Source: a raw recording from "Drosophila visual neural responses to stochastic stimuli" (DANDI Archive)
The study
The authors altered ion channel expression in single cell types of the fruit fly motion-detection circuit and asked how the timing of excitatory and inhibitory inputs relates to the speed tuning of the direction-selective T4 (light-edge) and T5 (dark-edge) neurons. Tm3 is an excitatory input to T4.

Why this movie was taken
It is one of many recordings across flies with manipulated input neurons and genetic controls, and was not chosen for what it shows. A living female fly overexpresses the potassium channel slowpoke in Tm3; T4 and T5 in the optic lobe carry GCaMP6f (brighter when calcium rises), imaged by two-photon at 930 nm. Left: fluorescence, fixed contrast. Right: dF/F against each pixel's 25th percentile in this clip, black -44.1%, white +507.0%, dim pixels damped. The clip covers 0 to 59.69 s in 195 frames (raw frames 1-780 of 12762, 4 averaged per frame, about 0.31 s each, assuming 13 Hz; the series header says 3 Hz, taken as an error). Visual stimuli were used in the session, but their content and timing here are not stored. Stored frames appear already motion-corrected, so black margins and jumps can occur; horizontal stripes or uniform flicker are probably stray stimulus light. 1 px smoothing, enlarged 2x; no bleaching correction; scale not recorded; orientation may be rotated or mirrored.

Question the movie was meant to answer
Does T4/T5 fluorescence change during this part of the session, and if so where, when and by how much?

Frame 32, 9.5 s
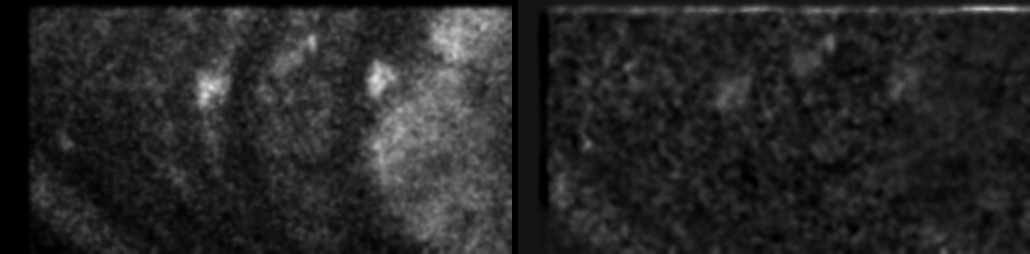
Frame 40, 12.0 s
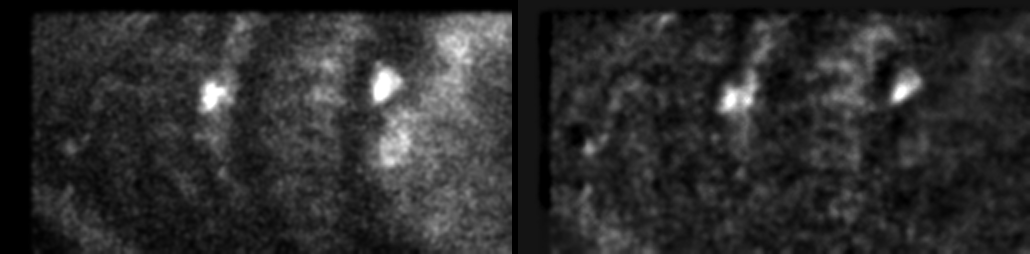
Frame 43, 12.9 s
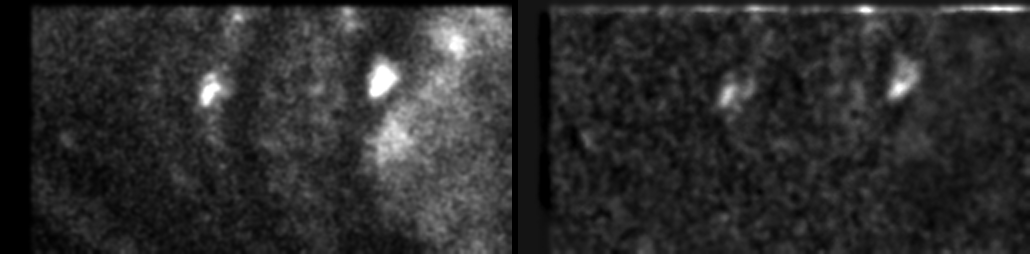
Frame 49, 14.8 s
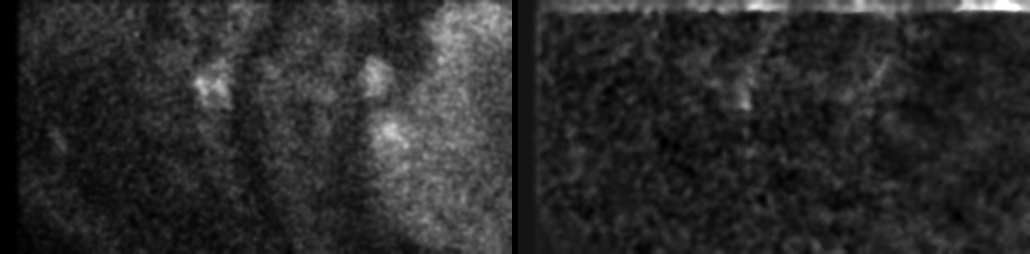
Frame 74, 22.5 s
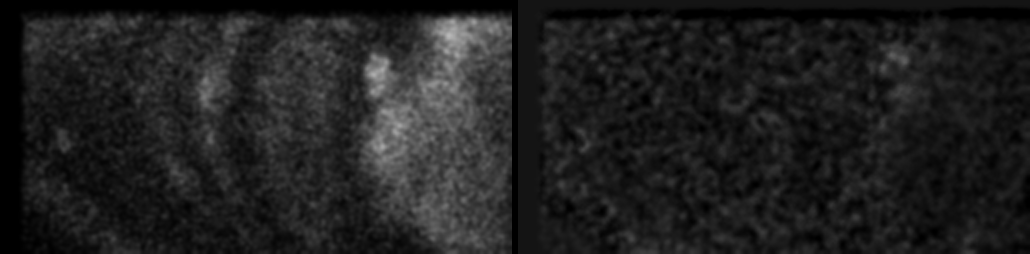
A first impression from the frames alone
Three compact structures brighten together for seconds, about 2-4 s after each rise in background light. Seen: all three brighten together at about 9.5-15.7 s, 36-40 s and from 59.1 s. The background rises at about 7, 32 and 56 s. Each plateau that the clip shows in full lasts about 4-6 s, outlasts the band responses, and ends before the background dims (about 22 and 45 s). The notes treated each plateau as a separate ambiguity between calcium and focus. Inference: recurrence at a similar lag in all three cycles makes random drift less likely. It points either to a slow, sustained visual response in particular neurites, or to a reproducible stimulus-linked brain movement. Known: T4/T5 responses to a passing edge are usually transient, so a plateau of seconds would be unusual if it is calcium. With only three cycles and redrawn borders, a stimulus-locked plane shift is at least as likely.

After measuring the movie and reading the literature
Slow light-phase glow recurs in two flies
In a fly's motion-vision centre, small patches glow together for about four to six seconds early in each of two complete bright parts of the stimulus cycle, and a patch in one of five other flies brightens at matching times, but whether this is calcium, movement or background light remains unsettled.

T4 and T5 neurons normally answer a passing edge briefly, and most band responses here last 1-2 s. Three compact structures stay bright longer. The patch beside the expanse (B) is raised at 9.5-15.7 and 36.0-40.0 s, and again from 59.1 s to the clip end; the border patch (C) and outer-band patch (A) largely share these periods. Background light rises at 7.4, 31.7 and 56.0 s. So the glow is real in 2 of 2 complete cycles, but less uniform than described: lags run from 0.9 to 4.3 s, A is broken in the second cycle, and at 33 s A and C join a band event that B hardly follows.

A second fly matters most. Searching five other flies with B's time course found one match, a border patch in rec_15982828 (r 0.80, null maximum 0.60), with raw r 0.88 near zero lag. That makes 2 of 6 flies, and points to the visual programme rather than drift, assuming both recordings ran the same programme. Three of the four negatives are sensitive: injected patches at 0.8 dF/F were recovered in 60 of 60 places.

The decisive test is not clean. With each movie's own motion, background and trend removed, the match falls to 0.28, its null being 0.29. With background alone removed it holds (0.62 against 0.25), and with motion alone narrowly (0.47 against 0.40). The second fly's patch is not explained by its in-plane motion (R2 0.17, chance median 0.15), but the main movie's B is strongly tied to motion (R2 0.50, chance 95% 0.29), and texture around the patches changes in plateau 1 (0.77-0.83 against 0.88-0.89 among quiet frames). Axial movement cannot be measured.

I put slow calcium in particular neurites or cells at about 50%, stimulus-locked movement at 30%, merged edge responses at 10% and background at 7%. What is seen is repeated, similarly timed brightening. Its cause, cell type, ON nature and link to slowpoke are untested.

Processing: averaging four raw frames could merge sub-0.3 s events but not create plateaus of 4-6 s. Stored motion correction could add false brightness at moving edges, which the B result leaves open. Gamma inversion and clipping only limit peak size. The excerpt, 780 of 12762 frames, gives two cycles, too few to prove phase locking. Seconds depend on the assumed 13 Hz.

The source paper could not be opened. The nearest paper opened, PMC13211874, shows slow light-onset T4 responses after C3 silencing; the compact border and neurite location and delayed onset are what is left as new, if the signal is calcium.

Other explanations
1. Stimulus-locked movement or axial plane shift: about 30%. For: B's motion R2 0.50 and the texture loss above. Against: A is not predicted; the second fly's patch is not explained by in-plane motion; margins of the two flies do not share a time course (rho -0.06 to 0.08). Axial motion unmeasured.
2. Merged ordinary edge responses of neighbouring terminals: about 10%. For: A's sub-peaks, and the 33 s event. Against: B is above threshold continuously for 4-6 s, while most band runs last 1-2 s.
3. Background light or scattered fluorescence that varies over space: about 7%. For: background plus trend leaves 0.37 and 0.51 of the variance in the two patches, and the two-fly match fails when motion and background are both removed. Against: patches are compact and fall several seconds before the background.
4. Random drift or spontaneous activity: about 3%. Against: two cycles and a second fly.
5. Effect of slowpoke overexpression: not supported. 1 of 3 Tm3-Slo flies, and the 1 RNAi fly, show it; 0 of 2 Mi1 controls do, but rec_15982390 had no clear fast responses and rec_15982315 a different plane.

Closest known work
Nearest opened: PMC13211874. T4/T5 hardly respond to full-field flashes in controls; silencing C2 or C3 gives strong T4 responses to light onset, later and slower-decaying with C3 block; C2, C3 and Mi1 show a transient then a sustained plateau. Same: slow GCaMP6f light-phase signals when the circuit is altered. Differs: other cells manipulated, axon-terminal ROIs. Left as new, if it is calcium: compact border and neurite structures that brighten seconds after the light rise and fall before dimming, separate from the band responses.
PMC5582866 (opened): flicker and apparent-motion responses of T4/T5 terminals; no multi-second patch in the passages read.
PMC5047565 (opened): T4/T5 terminal maps during 4 s of gratings; no separate slow structure in the passages read.
PMC10673857 (opened): responses to expanding discs, Dm9 slowest of the cells measured; no match in the passages read.

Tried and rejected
- Joint motion-and-background correction: cross-fly match falls to its null. Kept as evidence against independence.
- Motion as full explanation: not sufficient for A or for the second fly's patch, but large for B.
- One common lag for all three: rejected.
- B search in rec_15982824, 15982964, 15982315, 15982390: best r 0.60, 0.42, 0.40, 0.41, none above its null maximum (0.71, 0.66, 0.50, 0.51). Injection at 0.4 dF/F recovered 12, 58, 37, 48 of 60; at 0.8, 32, 60, 60, 60.
- F search in five other flies: none above its null.
- PMC9474608 unreadable; ten literature searches used.

